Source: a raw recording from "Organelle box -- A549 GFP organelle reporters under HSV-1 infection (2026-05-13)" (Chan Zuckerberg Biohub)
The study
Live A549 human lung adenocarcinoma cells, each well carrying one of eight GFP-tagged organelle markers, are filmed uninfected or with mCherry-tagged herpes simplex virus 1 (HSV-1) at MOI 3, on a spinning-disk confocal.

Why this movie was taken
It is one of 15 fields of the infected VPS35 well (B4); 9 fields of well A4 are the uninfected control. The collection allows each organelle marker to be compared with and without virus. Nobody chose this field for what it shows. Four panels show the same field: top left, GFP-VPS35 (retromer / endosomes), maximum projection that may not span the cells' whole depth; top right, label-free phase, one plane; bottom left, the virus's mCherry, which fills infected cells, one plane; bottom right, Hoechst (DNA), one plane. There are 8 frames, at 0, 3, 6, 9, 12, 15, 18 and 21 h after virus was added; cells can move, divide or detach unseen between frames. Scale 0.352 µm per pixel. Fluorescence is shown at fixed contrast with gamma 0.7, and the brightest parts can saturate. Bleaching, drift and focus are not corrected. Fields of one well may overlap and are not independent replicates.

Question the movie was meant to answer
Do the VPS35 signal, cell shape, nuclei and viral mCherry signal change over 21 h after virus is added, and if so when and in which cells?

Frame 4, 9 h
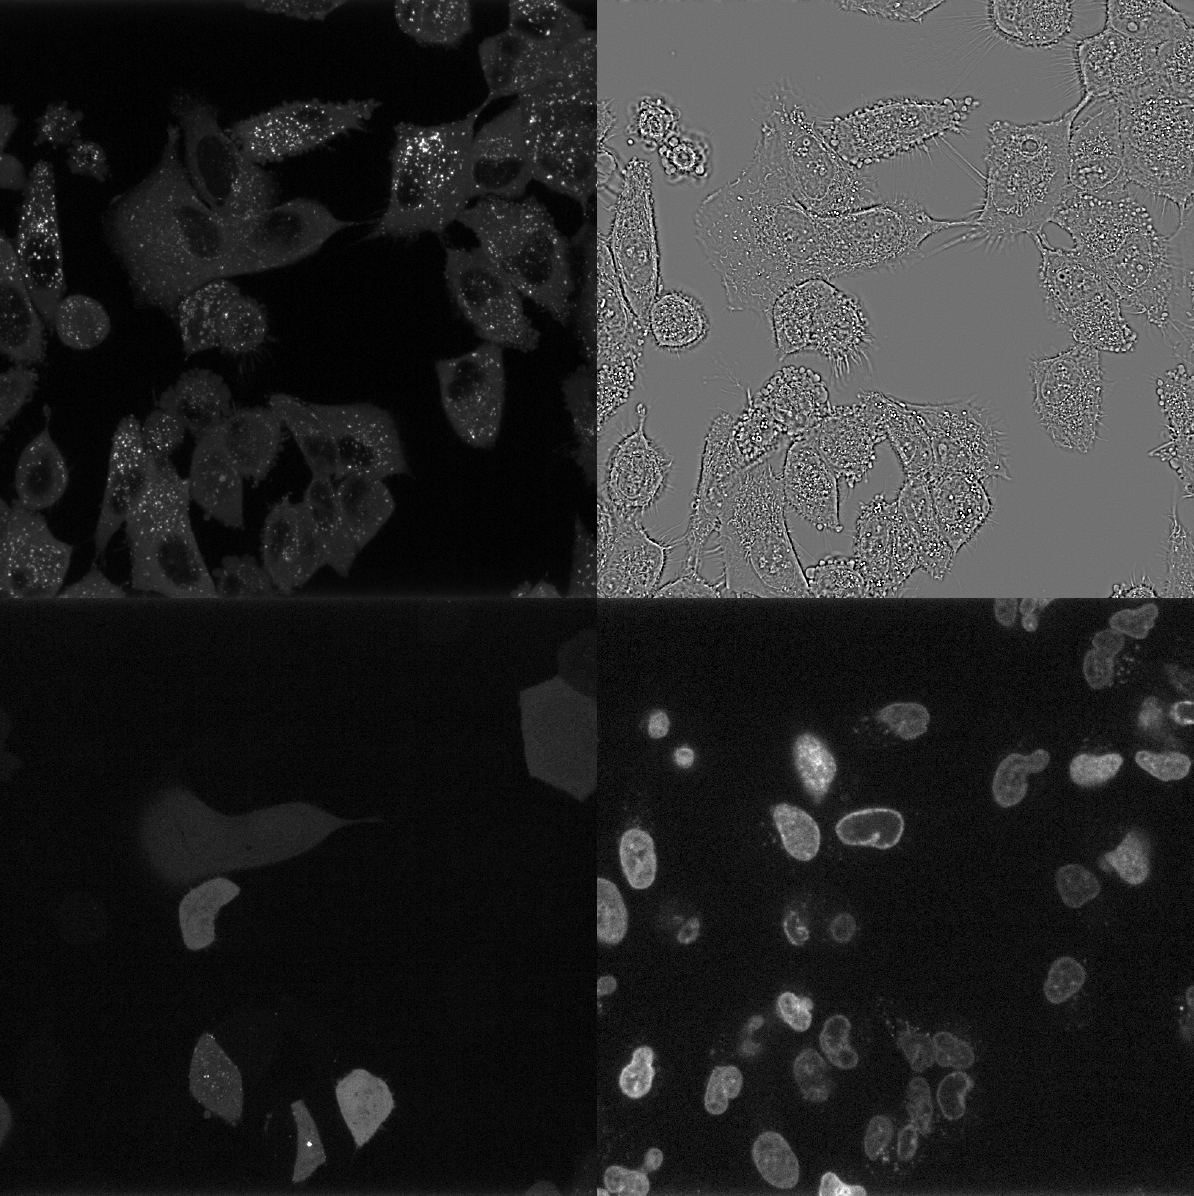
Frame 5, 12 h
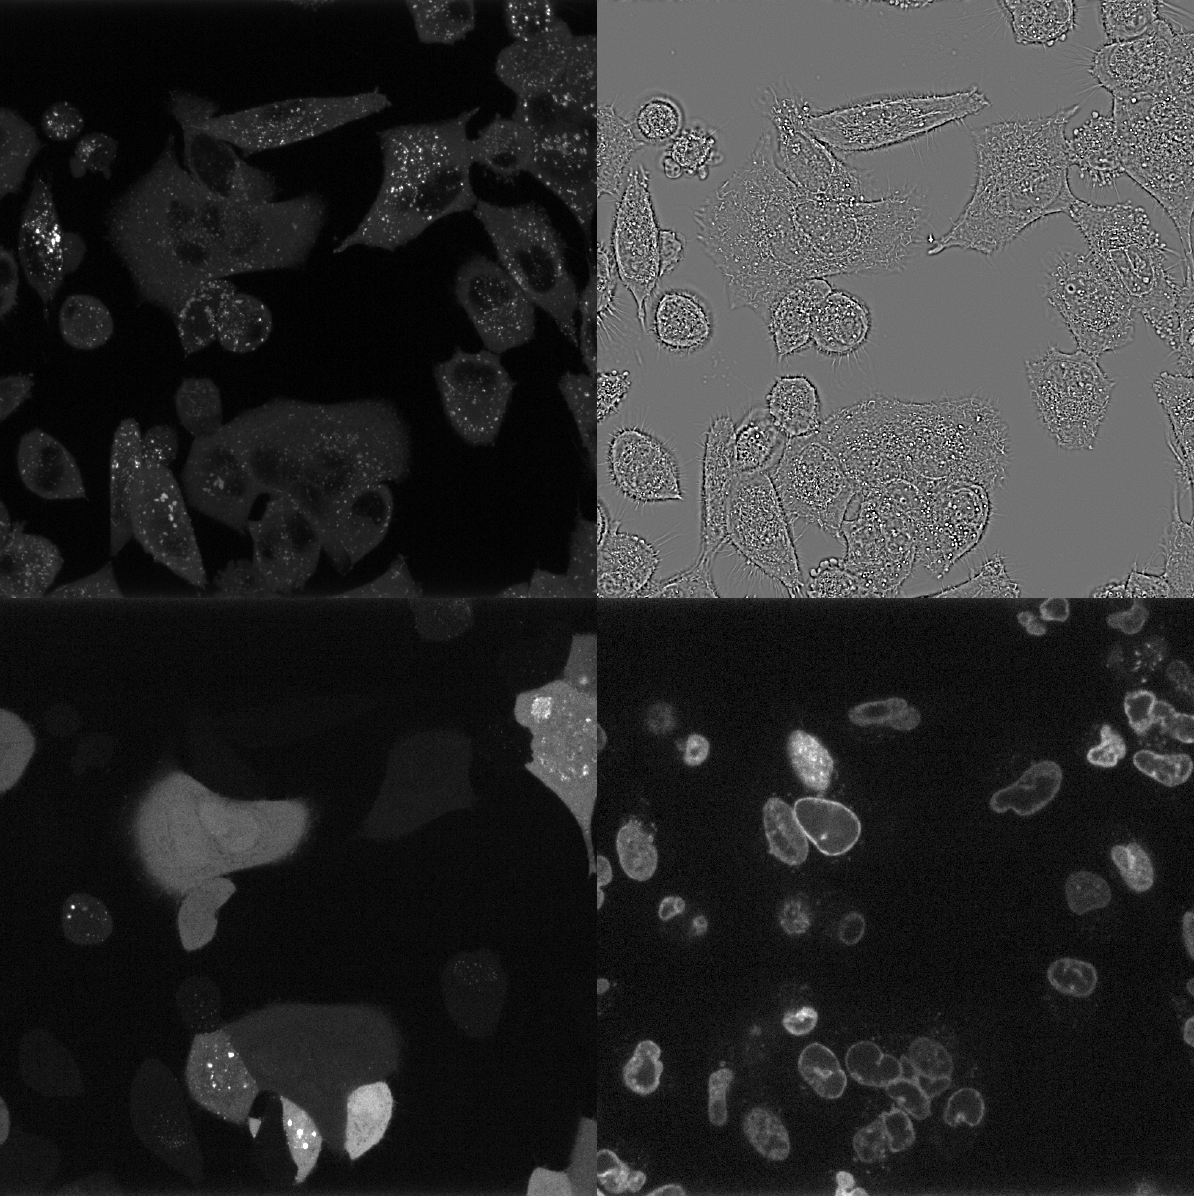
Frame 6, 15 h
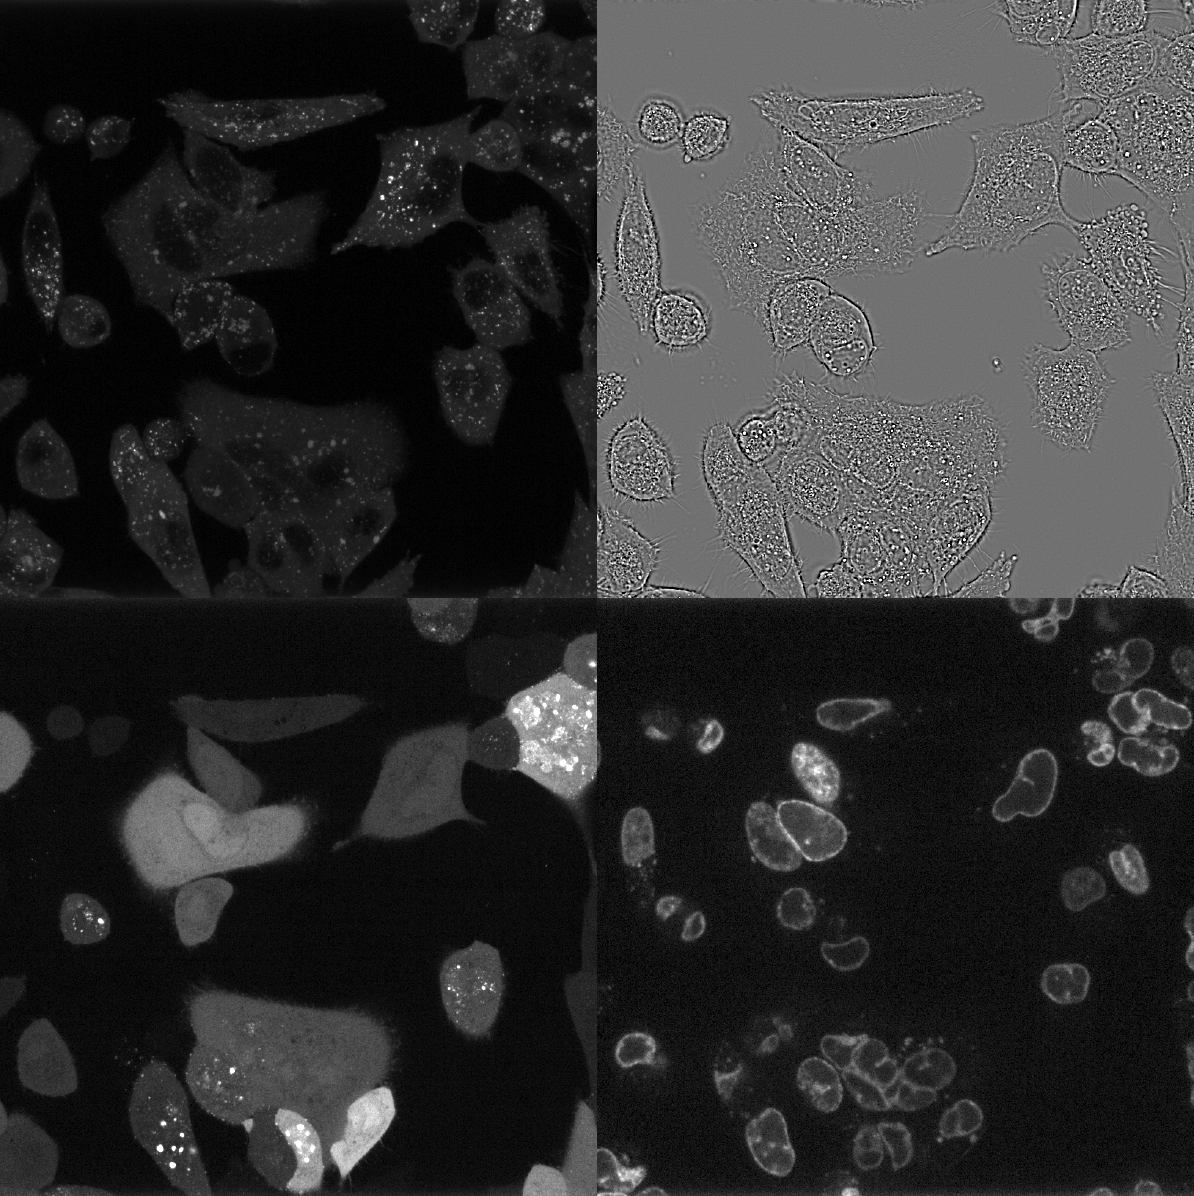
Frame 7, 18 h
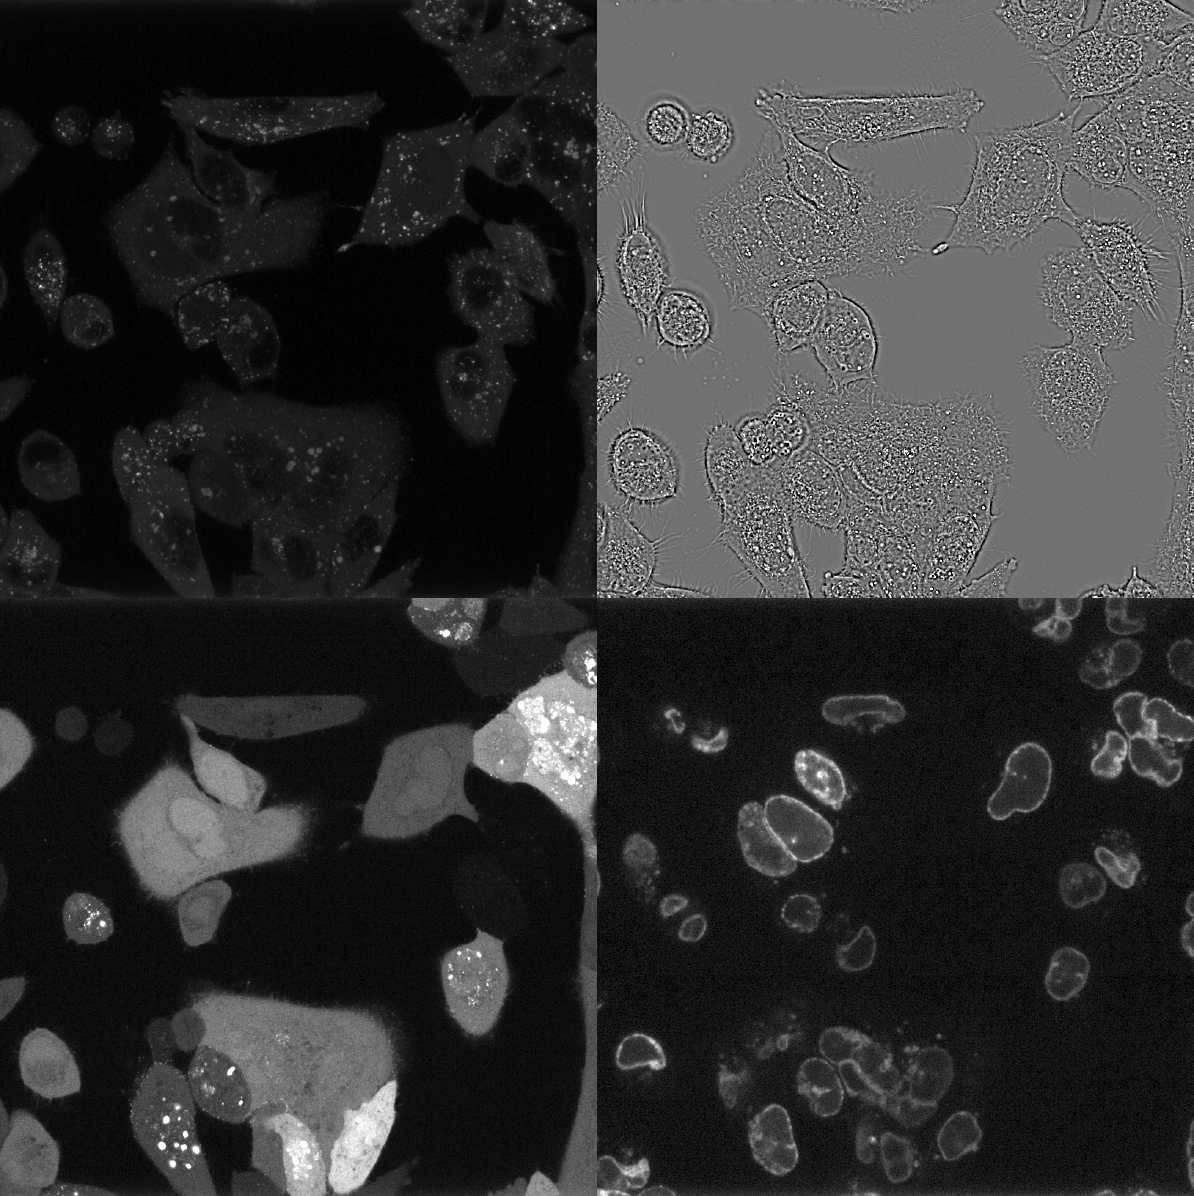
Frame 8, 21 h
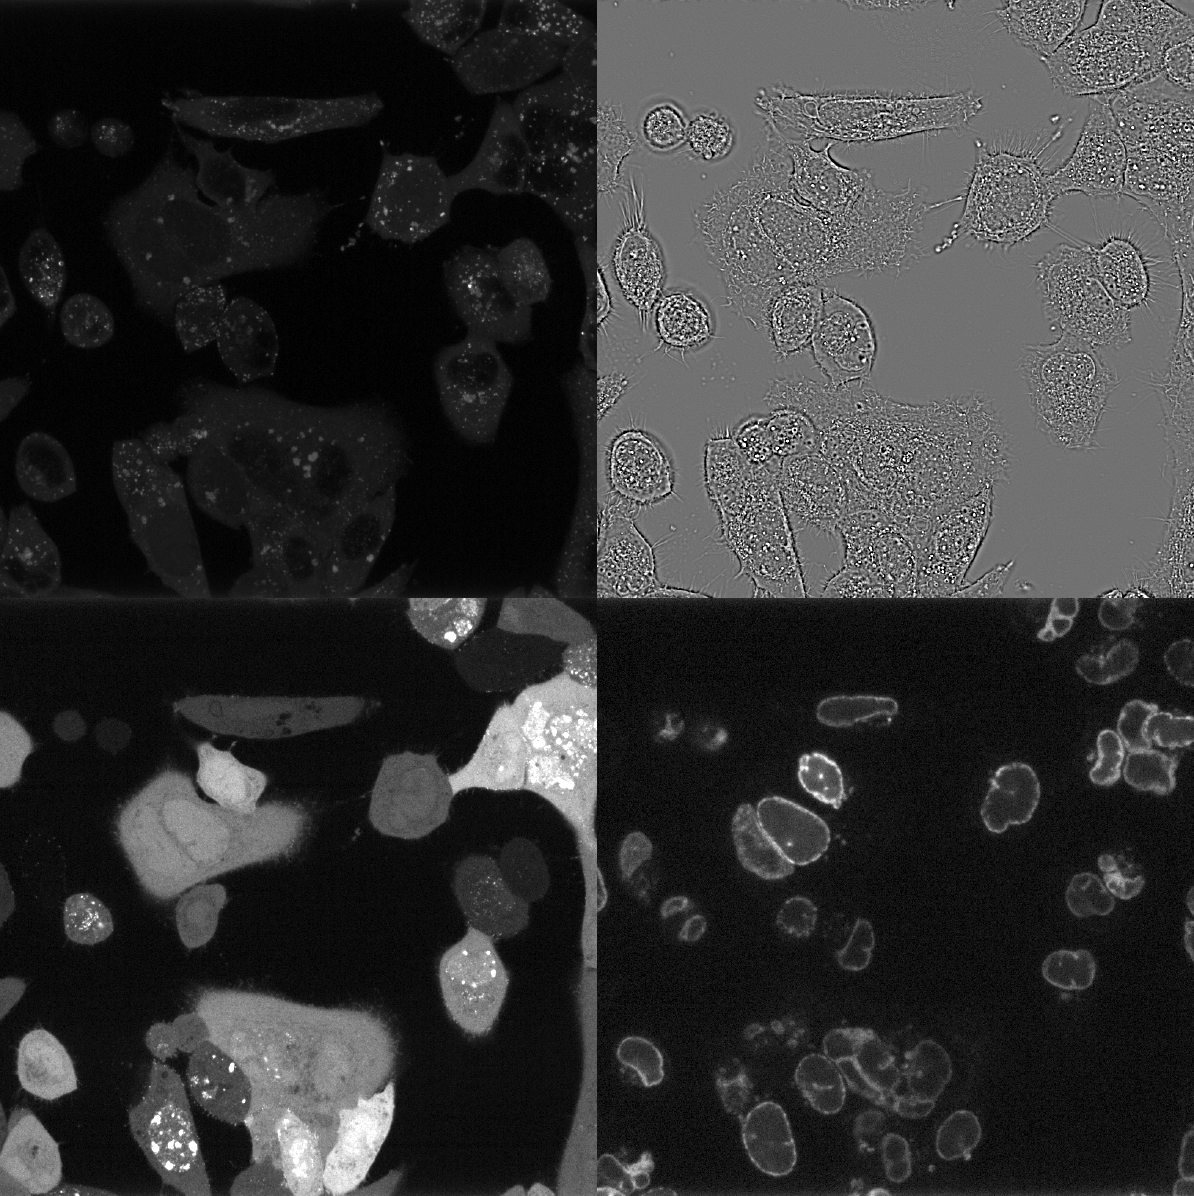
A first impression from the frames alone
MCherry body formation is a cell-specific state, not a simple result of high reporter level. Seen: the right-hand isolated cell already has mCherry puncta at 12 h while its diffuse signal is very low, and its late neighbour gains puncta by 21 h while still dim. The central fused cell is far brighter from 12 h on and stays smooth. The lower punctate cell barely brightens between 15 and 18 h yet keeps large bodies. A concentration threshold for aggregation would predict the opposite order. Inference: some cells divert the reporter into lysosomes, autophagosomes or viral assembly sites, and others do not, perhaps because viral stage, autophagy or virion uptake differs. Small puncta in dim cells could also be virions taken up from bright neighbours before the cell makes much reporter itself.

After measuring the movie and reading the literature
Many bright infected cells lack red viral bodies
In herpes-infected cells, some dim cells already hold red viral spots, in several of them inside the nucleus, while about half of the bright nuclei show none; this looks like known assembly or clumping of a tagged viral protein, but the tag and the cause are untested.

What could not be tested comes first: the mCherry tag is not stated, there is no capsid or lysosome stain in these movies, and mCherry is a single plane. The cause below is therefore inference.

The first reader's contrast is real. At 21 h, 34 of 64 bright nuclei in four infected fields show no body, whereas some cells hold spots when barely above background. Large bodies added by computer would have been found in 30 of the 34 smooth nuclei; the four brightest cannot be judged. Small puncta cannot be judged in any bright cell, since added ones vanish there. Bright bodies do increase weakly with diffuse level (rho 0.27), so level is a poor predictor rather than an irrelevant one. Two uninfected fields show none.

Where are the bodies? In the isolated cell 14 of 15 early spots are nuclear, where area predicts 41%; several other dim cells look the same, and their fine grains are followed by fewer large bodies. But this is not a rule. Among all 30 first-seen dim nuclei with enough spots, 17 lean nuclear, 4 significantly so, 1 is significantly cytoplasmic, and 4 have no nuclear spot; pooled, 134 of 184 are nuclear against 117 expected. I therefore withdraw a general nucleus-first claim. Intranuclear bodies argue against lysosomes, autophagosomes or virion uptake for that subset only. Cytoplasmic spots remain open; mean VPS35 is slightly higher there, but overlap counts are hardly above offset controls.

Grainy and then aggregated nuclei resemble those described for HSV-1 with fluorescent VP26 (PMC3432071), the nearest paper that I opened. What remains new is only following the same live cells against their diffuse signal. Smooth nuclei are as remodelled as punctate ones. A missing late partner is possible, in line with a late-protein threshold for nucleocapsid maturation (PMC12153267). So is a mixed stock: in pseudorabies virus a capsid fusion and a free reporter give these two appearances (PMC3116869).

Dim-stage puncta tended to predict later bodies (6/6 vs 10/30), but not significantly in the windows where puncta are detectable.

Could the data handling make this? mCherry and Hoechst are single planes, so projection cannot place cytoplasmic spots in nuclei, although optical thickness could blur in some lying just above. Size reduction and gamma can hide faint spots, clipping can hide bodies in the brightest cells, and a single plane can miss bodies elsewhere in depth. Only VPS35 is projected, which weakens that overlap test. Three-hour sampling leaves the order within an interval unseen. Fields come from one well, so counts are not independent replicates.

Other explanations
1. Lysosomes/autophagosomes: against for the intranuclear bodies by position. Not excluded for cytoplasmic spots, which are common. VPS35 gives no help: 8-14% of spots coincide vs 7-14% at a 7 px offset, though mean VPS35 at cytoplasmic spots is higher than at the offset in 4 of 4 fields (2.18 vs 0.85, 1.67 vs 1.01, 1.76 vs 1.14, 1.47 vs 0.97), a weak enrichment that I cannot interpret. ~5% for nuclear bodies, ~30% for cytoplasmic ones.
2. Virions taken up from neighbours: unlikely for large intranuclear bodies; possible for the dim cells whose first spots are cytoplasmic (4 of 30 with none in the nucleus). Untested. ~3% for nuclear bodies, ~30% for early cytoplasmic ones.
3. Mixed stock or reporter rearrangement (some genomes make free mCherry, others a fusion): would explain two persistent classes with equal chromatin change. No direct evidence. ~25% as cause of the smooth class.
4. Shortage of a late viral partner in smooth cells: ~35%; margination is equal, which neither needs nor favours it.
5. Focal plane: mCherry is one plane; bodies above or below it would be missed. 34 smooth nuclei in four fields make this unlikely as the whole cause, but it is untested. ~10%.
6. Noise, saturation or gamma: rejected for large bodies in 30 of 34 smooth nuclei, not for the 4 brightest nor for small puncta.
7. One common threshold in diffuse level: contradicted; a threshold in an unmeasured partner is allowed.

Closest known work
NEAREST: PMC3432071 (opened), Nagel 2012, HSV-1 with fluorescent VP26. Same: nuclei classed none, single, grainy or aggregate; mixtures of classes at one time; aggregation depends on tag, cell type and time. Differs: fixed Vero cells for the time course; in the passages read, no per-cell plot of bodies against diffuse level. LEFT AS NEW: only the same-cell, live comparison of diffuse level with bodies, in A549, with an unknown tag.
PMC12153267 (opened), Nobe 2025: late-protein threshold for progeny and nucleocapsid maturation in sorted HSV-1 cells. Same: not all infected cells reach the late assembly step. Differs: Us11 reporter, no bodies; here total diffuse signal does not predict them.
PMC3116869 (opened): pseudorabies VP26-mRFP is nuclear and punctate, free dTomato fills cells. Same two appearances, from two known viruses; differs in virus and cell.
PMC7948757 (opened): live staging of HSV-1 with tagged proteins; no smooth/punctate comparison in passages read.
PMC6570482 (opened): ICP4 diffuse, then foci with rising level; large cell variation.
PMC8673650, PMC10374626: not opened (abstracts).

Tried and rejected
A general 'bodies start in the nucleus' claim: tested in 30 dim nuclei and narrowed. Whole-field nuclear enrichment: not found. Automatic single-cell masks merged neighbours except for the isolated and left small cells; the left small cell gave 10/12 nuclear at 12 h, p=0.064, and 16/25 at 21 h, p=0.97; the isolated cell itself was 16/26, p=0.053 at 15 h and 11/20, p=0.31 at 21 h, so even there nuclear enrichment is clear only at onset. First named-cell matching took wrong nuclei for some cells, replaced in a check. Chromatin margination as predictor: no difference. VPS35 overlap: not consistent.

